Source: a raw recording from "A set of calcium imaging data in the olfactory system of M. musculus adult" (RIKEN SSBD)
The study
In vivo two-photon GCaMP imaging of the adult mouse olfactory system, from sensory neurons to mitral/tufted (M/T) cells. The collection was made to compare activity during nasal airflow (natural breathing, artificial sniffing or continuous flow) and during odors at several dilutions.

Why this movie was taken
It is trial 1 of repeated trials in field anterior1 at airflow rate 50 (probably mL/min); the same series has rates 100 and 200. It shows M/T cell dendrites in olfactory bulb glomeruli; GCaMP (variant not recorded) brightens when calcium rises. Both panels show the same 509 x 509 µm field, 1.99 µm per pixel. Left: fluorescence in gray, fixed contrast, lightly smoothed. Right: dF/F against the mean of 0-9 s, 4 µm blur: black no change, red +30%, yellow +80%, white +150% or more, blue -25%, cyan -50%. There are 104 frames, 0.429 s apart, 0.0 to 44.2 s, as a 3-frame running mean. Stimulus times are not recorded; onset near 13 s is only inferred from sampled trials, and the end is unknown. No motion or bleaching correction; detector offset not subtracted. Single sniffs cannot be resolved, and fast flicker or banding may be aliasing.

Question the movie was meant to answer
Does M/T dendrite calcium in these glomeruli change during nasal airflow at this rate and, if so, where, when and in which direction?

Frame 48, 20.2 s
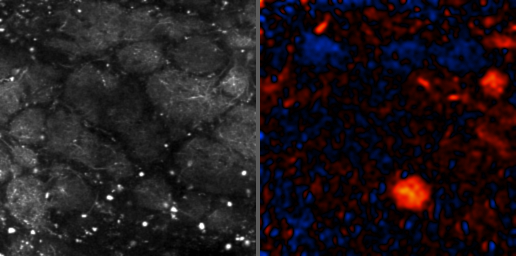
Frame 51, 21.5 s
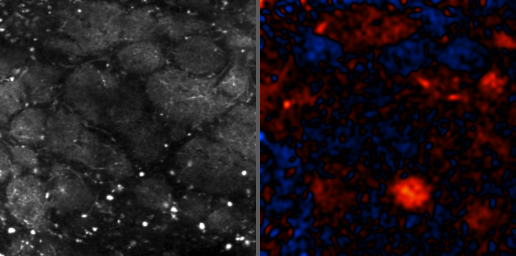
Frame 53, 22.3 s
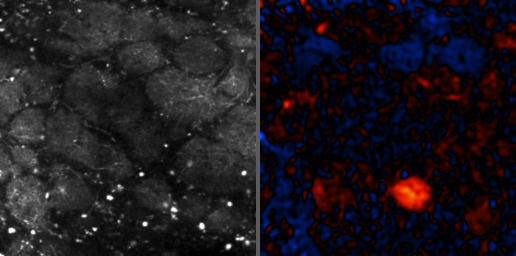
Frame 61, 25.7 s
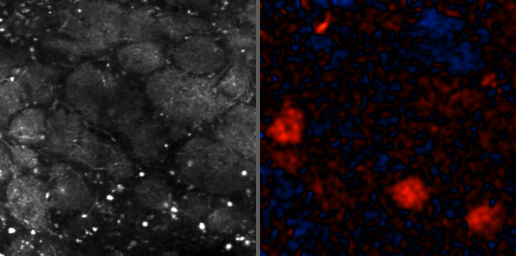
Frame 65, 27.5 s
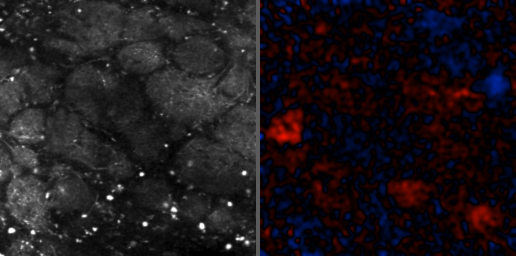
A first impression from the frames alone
Many glomeruli change state within a few seconds at 24-27.5 s without a field-wide calcium rise. Within about 3.5 s the left-edge glomerulus and the small lower-right one rise, the smaller oval and small upper-left glomerulus return to baseline, the lower-middle holdout loses most of its signal, the round right-hand tuft falls below rest, and a bright segment above the upper-left glomerulus fades. Changes of opposite sign clustered in time suggest a hidden network event, perhaps airflow ending, felt as release in some glomeruli and loss of drive in others. Chance clustering of independent tails is the alternative.

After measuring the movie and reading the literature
One smell-brain unit brightens after airflow seemingly stops
In all six recordings opened from one patch of one mouse's olfactory bulb, several units change together about ten seconds after nasal airflow starts, when the flow has probably just ended, and one of them brightens far more then than at any time during the flow.

The test that would settle the cause cannot be run: airflow was not recorded and its apparent duration never varies. What follows is a repeated event whose trigger is inferred.

In 6 of 6 movies of one field, a left-edge glomerulus rises by 21-28% between 20-23 s and 25.5-28.5 s, more than any same-lag control step. A small upper-left glomerulus recovers by 18-26% in 5 of 6, and a lower-middle one loses 18-39% in 5 of 6; both fail at rate 200. The changes cluster: across the four rate-50 trials, significant steps go from 4 of 21 glomeruli at 21.4 s to 15 at 25.7 s and 2 at 28.3 s. In the three trials not used for discovery, none of 2,000 rolled controls matched this; each movie alone also passes, and a late control period does not. Drift, focus and local spill do not explain it, and the running mean blurs timing but cannot make opposite changes in separate glomeruli.

The first description was too wide. The larger oval never rises significantly, the lower-right glomerulus does so in only 3 of 6 and fluctuates at rest, and the bright segment reverses sign at higher rates. The round tuft falls mostly before 23 s in the main movie. In that movie, starting the test at 20.5 s makes decaying tails at 20.6 s the largest cluster. Many of the 15 steps are small shared rises of 2-5%, so 'no field-wide rise' is only approximate.

Why call it airflow offset? In both higher-rate movies the field, still active, collapses with steepest fall at 23.6-24.0 s, and the left-edge rise follows at the same time at every rate. I put offset at 0.9. Against it, the left-edge trace creeps up from about 21 s in most lower-rate trials, which allows a slow process started at onset. Mechanism is untested: the left-edge glomerulus shows no dip during flow, so release from inhibition is no better than about even with altered sensory input.

The nearest paper opened, PMC13066794, describes off-phase activity in the same dendrites after odor. What may be new is an off-phase with airflow alone, and one glomerulus that peaks at 28-31% after flow at three rates, against 11-20% at onset. The probable source, Iwata 2017, and Wu 2017 could not be read. This is a new case of a known kind, in one field.

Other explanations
1. Chance clustering of independent tails: about 0.02 for the event as a whole. Against: 6/6 movies, held-out trials 0 of 2,000 rolls. For, in part: it explains the early tuft fall, the segment and possibly the lower-right glomerulus in the main movie; with a 20.5 s start the main movie's largest cluster is tails.
2. Fixed delay after onset, such as slow adaptation releasing inhibition during flow: about 0.07. For: left-edge creep from about 21 s. Against: field collapse at 23.6-24.0 s in 2/2 higher-rate movies; left edge flat to 23 s at rate 200. Needs varied duration.
3. Spontaneous brain-state event: about 0.01. It would not recur at the same time in 6/6.
4. Motion, focus, bleaching, haemodynamics: under 0.01.
5. Given offset, mechanism of the left-edge rise (none testable here): release from bulb inhibition about 0.45; resumed or rebounding sensory input, or odor or slow air exchange in a still nose, about 0.4; centrifugal input or arousal about 0.15.

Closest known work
NEAREST OPENED: PMC13066794 (passages read). Mouse M/T glomerular dendrites, GCaMP6f, awake: odor offset recruits distinct glomeruli, OFF anticorrelated with ON, persistent; release from inhibition proposed. Same: cell compartment, off-phase, seconds-long duration. Differs: odor in a constant airstream. LEFT AS NEW: a similar off-phase with airflow alone as the probable stimulus, in one field, and one glomerulus whose late peak is similar at three rates.
PMC3578271 (passages read): OFF juxtaglomerular neurons; varied durations prove offset-locking, the test missing here. Differs: interneuron somata, odor.
PMC6397952 (passages read): M/T cells selective for concentration decrements at constant airflow. Differs: spikes, odor.
PMC8059884 (passages read): suppressed M/T calcium nearly always with suppressed glutamate input; argues against assuming lateral inhibition.
PMC13116878 (passages read): basal glomerular activity depends on nasal airflow; steady state only.
PMC12506969 (passages read): airflow discrimination and bulb inhibition; no offset glomerular map in passages read.
PMC6596515 (Wu 2017, airflow patterns): not in the open collection, not read; could contain this.
PMC3027679, PMC3398873: abstracts only.

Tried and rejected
Run: independent-roll clustering with three window starts and two noise windows, in each of 6 movies and in held-out trials 2-4; late negative control; same-lag control steps per ROI; ring control; drift, repeated frames, puncta. Dropped: larger oval (0/6 significant rises), lower-right (3/6), bright segment (opposite sign at 100 and 200), tuft as synchronous (falls from 18.9 s in the main movie), precise left-edge latency (fits 19.8-24.2 s), a common map across rates (r 0.09).
Processing: the raw 45 s is seen only as 8-bit, gamma-coded frames with a 3-frame running mean. That mean blurs timing by about 0.4 s and adds autocorrelation, which rolling preserves; it cannot create opposite-sign changes in separate glomeruli. The unsubtracted detector offset makes percentages, not timing or sign, uncertain. Averaging four trials strengthens small common shifts, but each movie passes alone. The baseline (0-9 s) precedes the stimulus, so it cannot create the event. No depth projection is recorded.
Not possible: flow record, no-flow control, varied duration, another animal; 100_4 and 200_4 were beyond the opening limit.

